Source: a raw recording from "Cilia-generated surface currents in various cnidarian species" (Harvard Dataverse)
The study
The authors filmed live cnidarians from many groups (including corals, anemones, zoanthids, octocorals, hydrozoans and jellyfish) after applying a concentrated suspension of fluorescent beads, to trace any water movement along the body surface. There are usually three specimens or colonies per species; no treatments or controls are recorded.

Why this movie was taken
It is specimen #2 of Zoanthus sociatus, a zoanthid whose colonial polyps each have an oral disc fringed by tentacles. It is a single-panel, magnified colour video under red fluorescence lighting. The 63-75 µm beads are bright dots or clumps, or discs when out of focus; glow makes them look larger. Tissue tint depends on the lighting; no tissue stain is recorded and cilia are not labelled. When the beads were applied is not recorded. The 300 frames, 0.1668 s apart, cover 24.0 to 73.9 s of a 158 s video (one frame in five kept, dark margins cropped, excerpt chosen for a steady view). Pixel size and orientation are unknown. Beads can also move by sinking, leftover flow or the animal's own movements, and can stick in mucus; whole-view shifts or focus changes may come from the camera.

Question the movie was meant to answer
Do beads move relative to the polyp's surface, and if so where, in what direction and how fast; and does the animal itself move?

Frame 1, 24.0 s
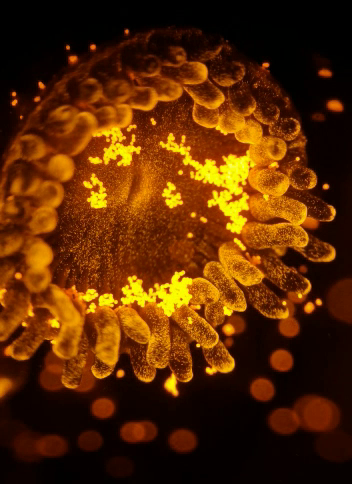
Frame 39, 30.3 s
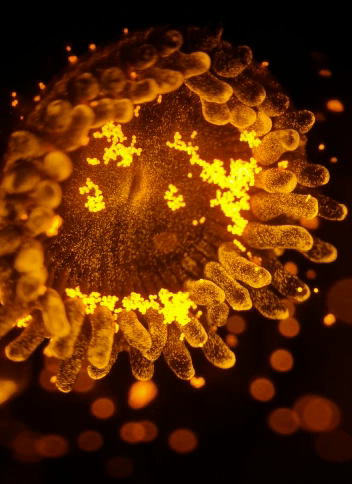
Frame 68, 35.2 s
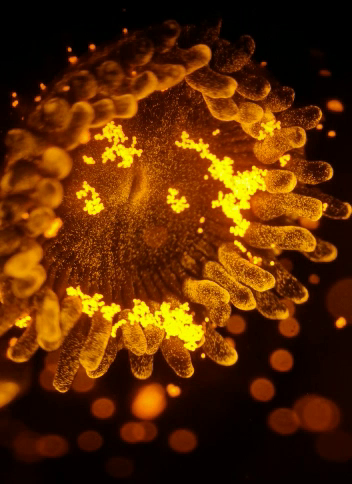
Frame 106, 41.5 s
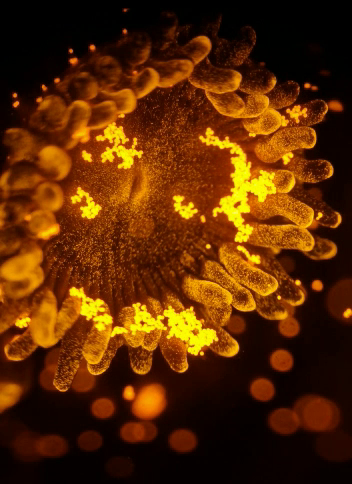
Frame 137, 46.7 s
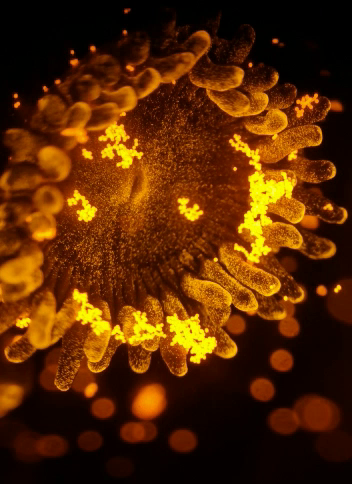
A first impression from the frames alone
Suspended beads seem to share one bulk drift that parts around the polyp, so 'inward return flow' may be ambient current. Seen: a small lump outside the crown, beyond the second loaded sector, drifts steadily sideways past it at about one apparent bead width per second from about 33 to 50 s. It passes a larger lump that does not move. Two loose beads outside the main loaded sector travel along the crown toward the opposite pole and later curve round it. The defocused spot over the disc drifts toward the mouth from the sector between the two loaded margins, and the inward-crossing loose beads enter from that same side. Inference: these paths fit one current crossing the polyp and splitting around it as an obstacle. That weakens the recirculation reading in my notes, because no loose bead is clearly seen entering inward from the opposite side. It strengthens surface transport, because cargo on the near side moves against this drift.

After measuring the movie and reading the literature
Loose beads mostly drift past the zoanthid polyp
Most loose particles tracked around and above this polyp drift the same way, past the mouth and out the other side, which fits a background water current better than the animal drawing water in, although five tracked stretches went the opposite way and no animal-free control film exists.

What is missing comes first. No animal-free or arrested-cilia film, no side view and no outside tracks on the upper-left side exist, so whether the drift is external is untested. Five tracked stretches also run opposite to it.

This zoanthid moves bead clumps outward across its oral disc. Some loose beads cross the crown inward, as if the polyp drew replacement water. The first reader suspected they rode a current.

Most upper-water beads support that. The camera is steady to 0.1 px. All 27 stretches selected by eye head within 60 deg of the image upper left; with the other listed stretches, counter-movers included, 29 of 34 do. One uniform drift explains 79% of squared velocity in the selected set and 59% in all 34; flow towards the polyp explains 17% and 7%. On the upstream side alone the inflow model reaches 39%, still below uniform, and all 7 downstream or side stretches leave. Synthetic inflow would have been recognised. Headings fan round the polyp, but an obstacle model adds almost nothing, so 'parting' is a visible fan and no more.

The defocused spot over the disc passes about 35 px below the mouth and continues beyond it.

Other movies agree in part. A second take of specimen 2 has 26 of 26 open-water tracks along the drift and specimen 3 has 4 of 4. Specimen 1 has only 1 of 23; its water below the crown heads lower left. Over its disc 10 of 13 beads pass the mouth, but several sharpen on the way and may be landing and then carried outward by the surface.

Two of the reader's details need correction. The 'unmoving' lump drifted left before blurring and stopping, probably on the floor. And motion differs by place and probably depth: the small lump reverses, objects near the right crown move outward, and a bead pair turns back. A vertical cell, a wake and sinking remain open.

Near-side clumps move outward against the drift at 1.1-3.9 px/s, so the drift cannot be carrying them; one far-side clump moves at 0.7-0.8 px/s. That fits surface transport, with foreshortening uncorrected and cilia inferred.

Selection by eye, oblique projection, median subtraction and a 50 s excerpt could all exaggerate uniformity. The source paper, in passages read, says water had settled and does not describe this drift. Ciliary flow beneath imposed flow is known in Porites (PMC7200650). The result is mainly a caution against reading suspended beads here as animal-made inflow.

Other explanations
1. Polyp-driven inflow as the main cause: about 15%. For: outward surface flow must be replaced; sink explains 39% on the upstream side alone; bead 48 enters over the crown; specimen 1 beads enter over the disc. Against: 7 of 7 downstream or side stretches leave; uniform is better in every subset. The upper-left side is unsampled.
2. Background drift plus a vertical cell at the near-side crown: about 50% as an addition to the main explanation. For: outward-moving objects there and a pair that turns back up. Against: depth is judged only from blur, and a wake or sinking could do this.
3. Sinking seen obliquely: about 5% as the main cause. It fits lumps that blur and stop, not specks moving up the image at 10-20 px/s.
4. Camera translation: excluded, at most 0.1 px.
5. Polyp expansion: tentacles move early, but specks drift in open water to near frame 300.

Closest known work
Nearest opened: PMC7200650 (passages): ciliary vortices near Porites tissue beneath parallel imposed flow, with arrested-cilia controls. Same layering idea. Left as new: only an apparent unimposed drift over a zoanthid whose surface cargo moves against it, without those controls.
PMC13111671 (opened): same dataset and outward surface transport; does not, in passages read, separate suspended beads.
PMC13319206 (opened, passages): black coral ciliary flow under laminar low flow; notes possible interaction with background flow.
PMC12377810 and PMC10038146 (abstract openings only): muscular inflow in pulsating corals; environmental flow slowed and recirculating behind gorgonian branches.

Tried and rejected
Could processing have made it? Stretches were chosen by eye from 206 linked tracks that mix tentacles, cargo and beads, and counter-movers were first left out of the fit; adding them lowers uniform from 79% to 59%. The oblique two-dimensional projection merges depths, so opposite layers can look like one field or hide each other, and foreshortening can bias near and far cargo speeds. Temporal-median subtraction hides slow or still objects and so favours steady drifters. The 50 s excerpt and the crop leave the upper-left side unseen. Time-coded projections were used only for viewing; velocities come from linked, template-tracked or speck positions.
Other: first script gave no output, rewritten. Per-sample fit (uniform 0.69, sink 0.01, uniform+radial 0.745) replaced by one value per stretch. Cylinder model gained almost nothing. Template tracking of the right-hand bead stuck on static structure; its linked track 133 was used instead.

